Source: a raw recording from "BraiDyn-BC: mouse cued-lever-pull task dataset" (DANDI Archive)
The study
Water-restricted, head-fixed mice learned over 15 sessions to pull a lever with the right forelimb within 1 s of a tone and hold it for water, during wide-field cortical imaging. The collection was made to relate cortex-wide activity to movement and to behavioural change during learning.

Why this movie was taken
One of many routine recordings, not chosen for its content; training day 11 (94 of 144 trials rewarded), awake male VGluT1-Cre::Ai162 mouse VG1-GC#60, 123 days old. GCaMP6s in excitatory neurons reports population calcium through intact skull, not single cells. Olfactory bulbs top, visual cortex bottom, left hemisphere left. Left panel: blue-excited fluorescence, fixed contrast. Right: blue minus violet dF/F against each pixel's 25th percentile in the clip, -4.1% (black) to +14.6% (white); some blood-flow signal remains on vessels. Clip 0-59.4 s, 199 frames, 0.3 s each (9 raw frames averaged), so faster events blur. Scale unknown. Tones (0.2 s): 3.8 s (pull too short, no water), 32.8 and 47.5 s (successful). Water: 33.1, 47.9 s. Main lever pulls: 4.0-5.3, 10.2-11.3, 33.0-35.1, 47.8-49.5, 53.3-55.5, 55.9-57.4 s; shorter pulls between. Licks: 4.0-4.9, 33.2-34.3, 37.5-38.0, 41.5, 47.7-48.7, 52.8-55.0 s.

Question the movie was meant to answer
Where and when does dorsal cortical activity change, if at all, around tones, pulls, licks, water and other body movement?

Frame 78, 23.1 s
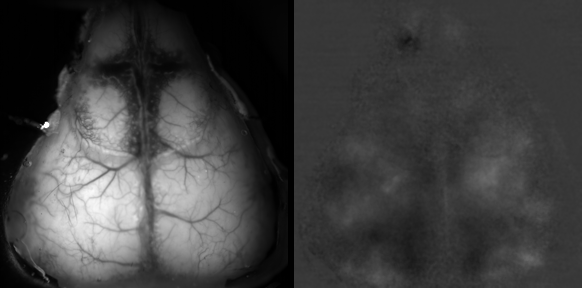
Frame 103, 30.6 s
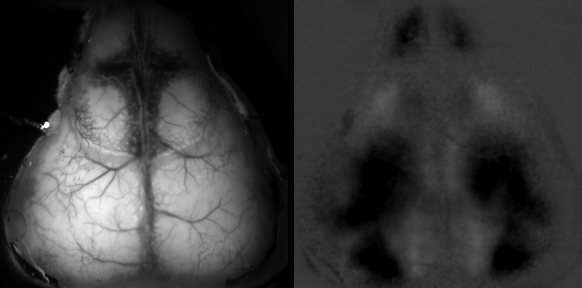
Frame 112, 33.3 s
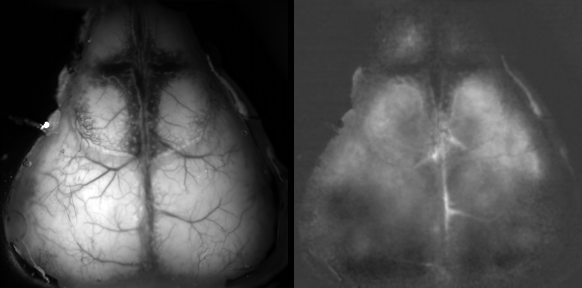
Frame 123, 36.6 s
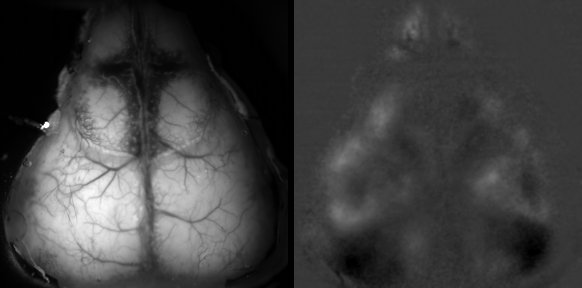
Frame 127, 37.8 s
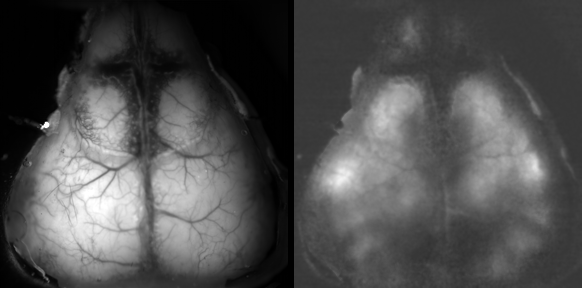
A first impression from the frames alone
Mirror-image small cortical sites switch on and off separately from each other and from surrounding cortex. Seen: a compact left spot stands out at 23.1, 23.7 and 25.2 s with little around it, again within larger activity at 15.0 and 28.8 s, and at 39.0-42.3 s. At nearly the same place there is a dark spot at 0-3.3, 50.7-51.3 and 59.4 s. The approximate mirror site is the weak centre of the right ring at 16.8, 28.8 and 57.6 s, yet a right spot near there is active almost alone at 36.6-37.2 s and weakly at 52.5 s. The notes treat these as unrelated foci and rings. Inference: this may be one limb or trunk representation whose excitatory neurons follow single-paw contact or posture, or are locally inhibited while neighbours fire. A fixed skull or vessel feature could mimic the left spot, but independent switching on the two sides is harder to explain that way. Position was judged by eye.

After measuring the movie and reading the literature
Small paired cortical spots sometimes flicker one-sidedly
In one awake mouse, small spots at mirror-image places in the body-sense cortex sometimes brighten or dim on one side only (8 of 33 local changes in this minute), a small deviation on top of activity that the two sides largely share, and the same happens less or equally often in two other recordings of that mouse.

What speaks against the claim comes first. Of 33 local on or off events at the two sites, 8 were strictly one-sided, 16 shared and 9 mixed. The number of one-sided frames, 52, lies inside what sliding one trace against the other gives (33-79). Each core shares 97% of its variance with its surround and the two sides correlate at 0.90. The tests that the limb explanation needs, paw video, touch mapping, atlas registration and the raw violet channel, could not be run.

What is seen: small foci at mirror-image positions in medial somatosensory cortex. The left site reflects onto the weak centre of the right ring within about 1 px; the right focus seen alone is 6-7 px off. Core minus surround reached +1.9% on the right at 36.6-37.2 s and +1.1% and +2.2% on the left at 23.7-25.2 and 39.9 s, against frame variability near 0.12%. They are present in blue light alone and are not motion.

The left spot is several overlapping foci, not one fixed unit. Its dark phase is half as deep in blue at 0-2.1 s and nearly gone by 2.7-3.6 s, so correction beside veins makes part of it. Display clipping prevents rebuilding violet next to it.

Does it repeat? Strictly one-sided events were 7 of 27 in the same mouse's rest movie and 5 of 46 on day 15. It is a recurring minority event in 3 of 3 movies of one mouse; other mice were not mapped at this site. The left-right correlation of the local component is 0.07 here, 0.30 at rest and 0.52 on day 15; only day 15 lies outside its null. Thus a special uncoupling in this clip is unlikely.

Processing could contribute. Averaging nine frames hides fast shared events, the baseline is set by a one-minute excerpt, violet subtraction shapes the dark phase, and subtracting a surround exposes the small remainder that any two patches may share poorly: about one mirror pair in ten is as one-sided.

The most likely biology, untested, is unequal activity within the body map, perhaps from paw or trunk contact, not separable from ordinary local fluctuation. Neither site follows pulls or the load sensor here, although both do follow pulls on day 15. Nothing supports inhibition: the ring centre still rises.

The dataset paper does not report this in the text read. The nearest opened work describes spontaneous limb motifs as bilateral (PMC7026117). What remains new is one pair of sites in one mouse.

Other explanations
1. Ordinary unrelated small-scale fluctuations, picked by eye (about 35%). For: one-sided frame counts sit inside the slide null in this clip and the rest movie; 8-11% of mirror pairs in this mouse's three movies have local r below 0.1; a one-sided fraction at least as large as here occurs in about 11% of pairs. Against: individual foci of about 2% far exceed frame noise. This shades into the first explanation; the data do not separate them.
2. Residual blood flow or correction error on the left (about 12% for the whole, more for the dark phase). For: flanking veins; dark spot fades in blue but not after correction; blue-only left-right r is higher (0.26) than corrected (0.14). Against: right focus has estimated violet -0.01%, left 39.9 s focus equal in both.
3. Local inhibition while neighbours fire (about 2%). The ring centre only rises less (+0.82% against +2.15% at 16.8 s); nothing separates weaker drive from inhibition.
4. Motion or skull mark (about 1%). Shifts explain at most 1%; a bright dot lies in the right focus, which is larger and elongated.

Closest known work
Nearest opened: PMC7026117 (passages): spontaneous forelimb, hindlimb and whisker motifs in mouse voltage-dye imaging; same: body-map-shaped spontaneous events; differs: analysed in one hemisphere and stated to be bilateral. Left as new: only the one-sided minority of events at one small pair of sites in one mouse.
PMC5328594 (opened, passages): spike-linked cortical calcium maps; barrel cortex neurons go with both hemispheres, thalamic neurons with one-sided as well as bilateral maps; area scale.
PMC10097678 (opened, passages): passive forelimb displacement activates contralateral forelimb S1 and M1; imposed, not spontaneous, movement.
PMC11035633 (opened, passages): wide-field links between hemispheres across states, area level.
PMC12307678 (opened): same dataset, region averages.
PMC8795561 (not opened, search abstract only): mostly ipsilateral somatosensory networks by fMRI with silencing.

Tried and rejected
Earlier statement that one-sided switching is clearly reduced or absent in the mouse's other recordings: wrong by my own counts and withdrawn. Motion: 0-1% of contrast. Lagged coupling: best r 0.07-0.25. Pull and load-sensor locking in this clip: none. Violet reconstruction at (100,185): abandoned, blue display clipped. Fixed punctum as a special object: at the registered place peaks of 0.67 and 0.93% occur in the other two movies against 0.91% here.

